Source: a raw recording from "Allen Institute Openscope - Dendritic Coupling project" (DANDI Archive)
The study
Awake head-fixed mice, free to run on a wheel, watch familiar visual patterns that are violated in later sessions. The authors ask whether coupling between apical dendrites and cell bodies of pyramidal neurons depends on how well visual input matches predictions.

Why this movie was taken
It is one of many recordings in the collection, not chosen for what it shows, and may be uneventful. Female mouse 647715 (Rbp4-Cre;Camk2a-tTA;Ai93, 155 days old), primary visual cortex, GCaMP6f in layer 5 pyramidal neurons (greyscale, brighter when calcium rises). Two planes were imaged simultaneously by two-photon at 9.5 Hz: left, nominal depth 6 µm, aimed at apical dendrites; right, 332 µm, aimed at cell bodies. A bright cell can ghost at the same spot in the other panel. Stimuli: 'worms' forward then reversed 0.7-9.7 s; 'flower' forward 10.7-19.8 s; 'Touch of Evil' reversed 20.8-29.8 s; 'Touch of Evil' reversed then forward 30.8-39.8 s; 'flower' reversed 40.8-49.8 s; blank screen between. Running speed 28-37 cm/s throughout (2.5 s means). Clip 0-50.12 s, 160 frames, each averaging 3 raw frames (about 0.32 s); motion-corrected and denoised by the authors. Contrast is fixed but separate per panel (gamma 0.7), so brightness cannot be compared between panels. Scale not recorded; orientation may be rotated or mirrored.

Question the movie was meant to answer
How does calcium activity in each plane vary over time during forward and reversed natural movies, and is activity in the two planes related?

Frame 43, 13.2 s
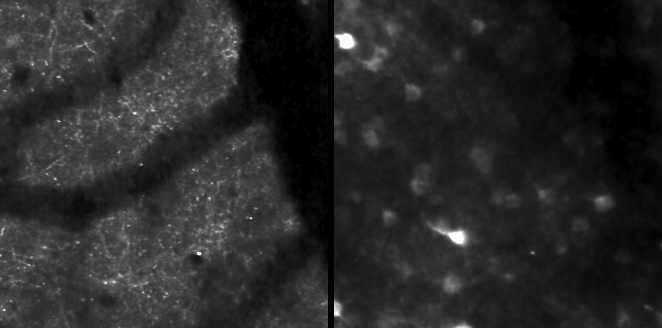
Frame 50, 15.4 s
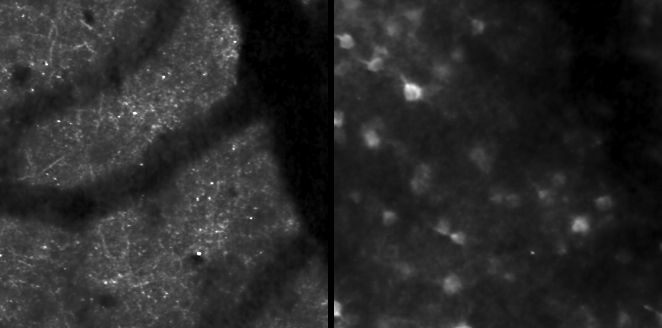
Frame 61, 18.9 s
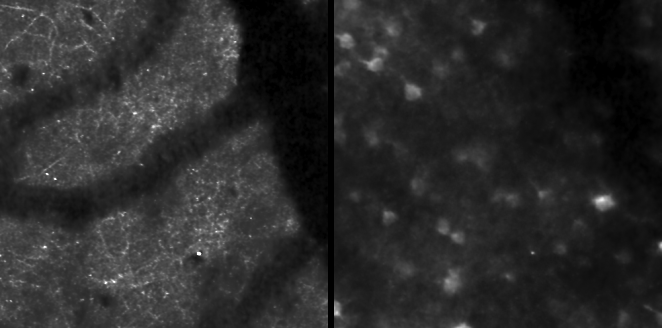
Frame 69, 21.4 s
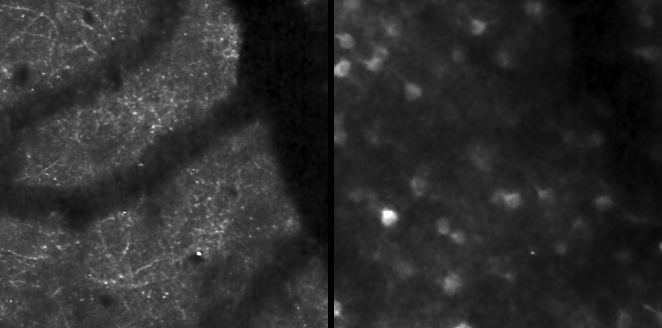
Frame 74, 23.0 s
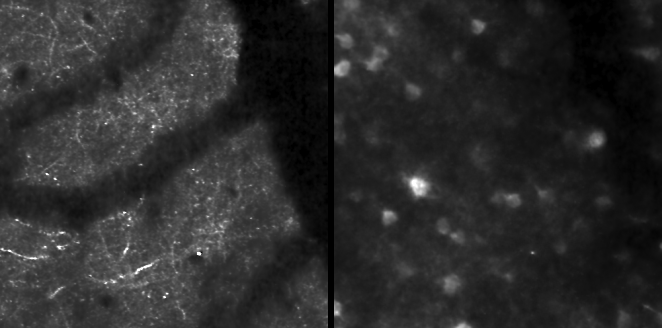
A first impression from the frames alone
The corner soma seems selective for 'flower' and responds near mirror-image times when it is reversed. Seen: this soma is strongly active only in the two flower movies among sampled frames. It is saturated at 13.2-14.2 s and bright at 19.5-19.9 s forward; it is raised at about 41.3-41.6 s and saturated at 46.3-47.3 s reversed. If playback is exactly mirrored, forward and reversed times showing the same content add to about 60.5 s. The saturated periods pair as 13.2 with 47.3 s and 14.2 with 46.3 s. The other pair, 19.5 and 41.6 s, adds to 61.1 s, which a short response and indicator delay would allow. Inference: the cell may respond to the same image content whichever way time runs. That would make it content-driven, not a signal of violated order. It partly competes with the preserved-order reading, since the neighbour and process-bearing cells miss their mirror times by about 2 and 4 s.

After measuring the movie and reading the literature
One neuron fires only for the flower movie
One nerve cell in a mouse's visual cortex fired only during the 'flower' movie (3 of 3 showings, none of 7 other movie showings) and at the same forward moment four days later, but whether it truly marks the same moment when the movie runs backwards is not established from one showing.

The test that matters most for the first reader's inference came out against it. The corner cell's mirror match is the best of 13 cells, and after allowing for that choice it is no better than chance (family-wise p 0.24 raw, 0.65 deconvolved). Repeats of reversed flower in this mouse, which would settle it, are not available.

What is seen is solid. The cell fired in 3 of 3 flower presentations on two days and in 0 of 7 other movie presentations. Forward, it bursts at 13.0-14.6 s and 19.2-19.9 s; reversed, weakly at 41.3-41.6 s and strongly at 46.3-47.3 s after a slow ramp. The pairs sum to 60.3 and 61.1 s, where mirroring predicts about 60.55 s plus twice the delay: close, but 0.8 s apart. Four days later the cell was re-found and its first burst began 2.4 s into the movie, as before (r=0.96), with the mouse almost still rather than running.

Processing could not have produced this selectivity or its repeat on another day. It could affect details: three-frame averaging and the authors' denoising limit timing to about 0.3 s or worse and may soften the ramp, and clipping hides the true sizes. Unclipped rim pixels keep all four peaks and show the forward main burst somewhat larger than the reversed one (0.54 against 0.41 before baseline subtraction).

Taken alone, the cell's flipped traces correlate at 0.95 and no rotation equals that. But the main burst alone fits anything (0.99), and it lies where 'mirrored' and 'delayed but in order' coincide. Only the small second pair separates them, and its reversed burst comes about 0.7 s after movie onset, when 7 of 38 cells rise. An ordinary onset response is disfavoured, since forward flower onset raises this cell by 15-23 against 104, but is not excluded. Other cells do not mirror: 4 of 12 keep forward order delayed by 1.8-2.7 s, and 0 of 12 have their dominant peak at the mirror time. The day-159 turn-round time of about 5.85 s is inferred from other cells, so that trial shows a reproducible reversed response, not mirroring.

My best account is ordinary visual selectivity for something about 3 s into the movie; that the same content drives the cell backwards is about even odds. It is not purely a violation signal, as unviolated playback drives it strongly. The cause is untested; a movie roughly symmetric in time about 3 s could explain both kinds of cell (inference).

No paper from this dataset was found. Sparse, movie-locked V1 episodes across weeks are published (PMC8397750). What would be new, direction-invariance, is not established.

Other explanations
1. Forward order kept with a delay (about 30% for the main burst). By dominant peak, 4 of 12 cells have reversed peaks 1.6-3.0 s after the forward time, (66,40), (121,0), (150,67) and (223,244), while 0 of 12 fall within 0.6 s of the mirror time allowing 0.15-0.2 s latency; the corner cell itself fits neither window by that measure (delay 3.2 s, sum 8.6 s). The mirror and delay lines cross near content 3 s, where the corner burst lies, so that burst cannot choose between them. Untested idea: the flower content is roughly time-symmetric about 3 s, giving both patterns without memory of order.
2. The 41.4 s burst is a movie-onset response (about 35%). For: 7 of 38 cells, this one included, rise by more than 20 there. Against: this cell rises by 104 at reversed flower onset but only 15-23 at the two forward flower onsets and at most 13 at the other movie onsets (two non-flower onsets, ToE reversed in main and worms on day 159, are uninformative because the cell was still decaying). A response to whatever image begins reversed flower is both onset and content, and is not excluded.
3. Chance selection of the best of 13 cells for the mirror match (about 35%): family-wise p 0.24-0.65.
4. Violation signal (under 5%): it fires strongly in unviolated forward flower on both days.
5. Running (under 3%): speed steady in main; first day-159 burst with the mouse almost still.
6. Motion, splice or crosstalk (under 3%): sharp cell, in place, re-found on another day.
Likelihoods are judgements and overlap.

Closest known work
Nearest: PMC8397750 (opened at matched passages): mouse V1 cells show sparse spiking episodes precise in movie time across weeks with unstable gain, to a Touch of Evil clip. Same: sparse movie-locked episodes across days. Left as new here: only the possible match in reversed playback, which is not established. 
PMC10619982 (opened at matched passages): 'movie-fields' in mouse visual areas; scrambling frame order largely spares visual-cortical selectivity. Differs: scrambled, not reversed; electrophysiology. 
PMC10860604 (opened at matched passages): somata and apical dendrites under pattern violation; no reversed movies in those passages. 
PMC12975128 (opened, no match for reversed or backward). 
PMC10192216, PMC10849505 (abstracts only): earlier OpenScope dataset; learned sequence timing in V1 layer 2/3.

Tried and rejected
Population mirror: rejected (mean flipped correlation at most 0.05 over 11 cells; 1 of 13 pass individually; 0 of 12 dominant peaks at the mirror time). Population same-elapsed-time repeat: absent at zero lag (mean -0.11). Positive control: the population method detects the forward repeat across days with the corner cell left out (cosine 0.59 over 2-6 s; cell-shuffle 99th percentile 0.44). Main burst alone as evidence for mirroring: rejected, any single burst matches (0.99). 'Forward then reversed' as an independent mirror test: rejected, switch time not recorded. rec_15984520: cell out of frame. Apical same-spot signal as dendrite: rejected as probable crosstalk. A check was a syntax error, redone as a check. After the first draft I added family-wise, onset, rim-pixel and peak-count tests; the first and last went against the mirror reading and I lowered its probability.

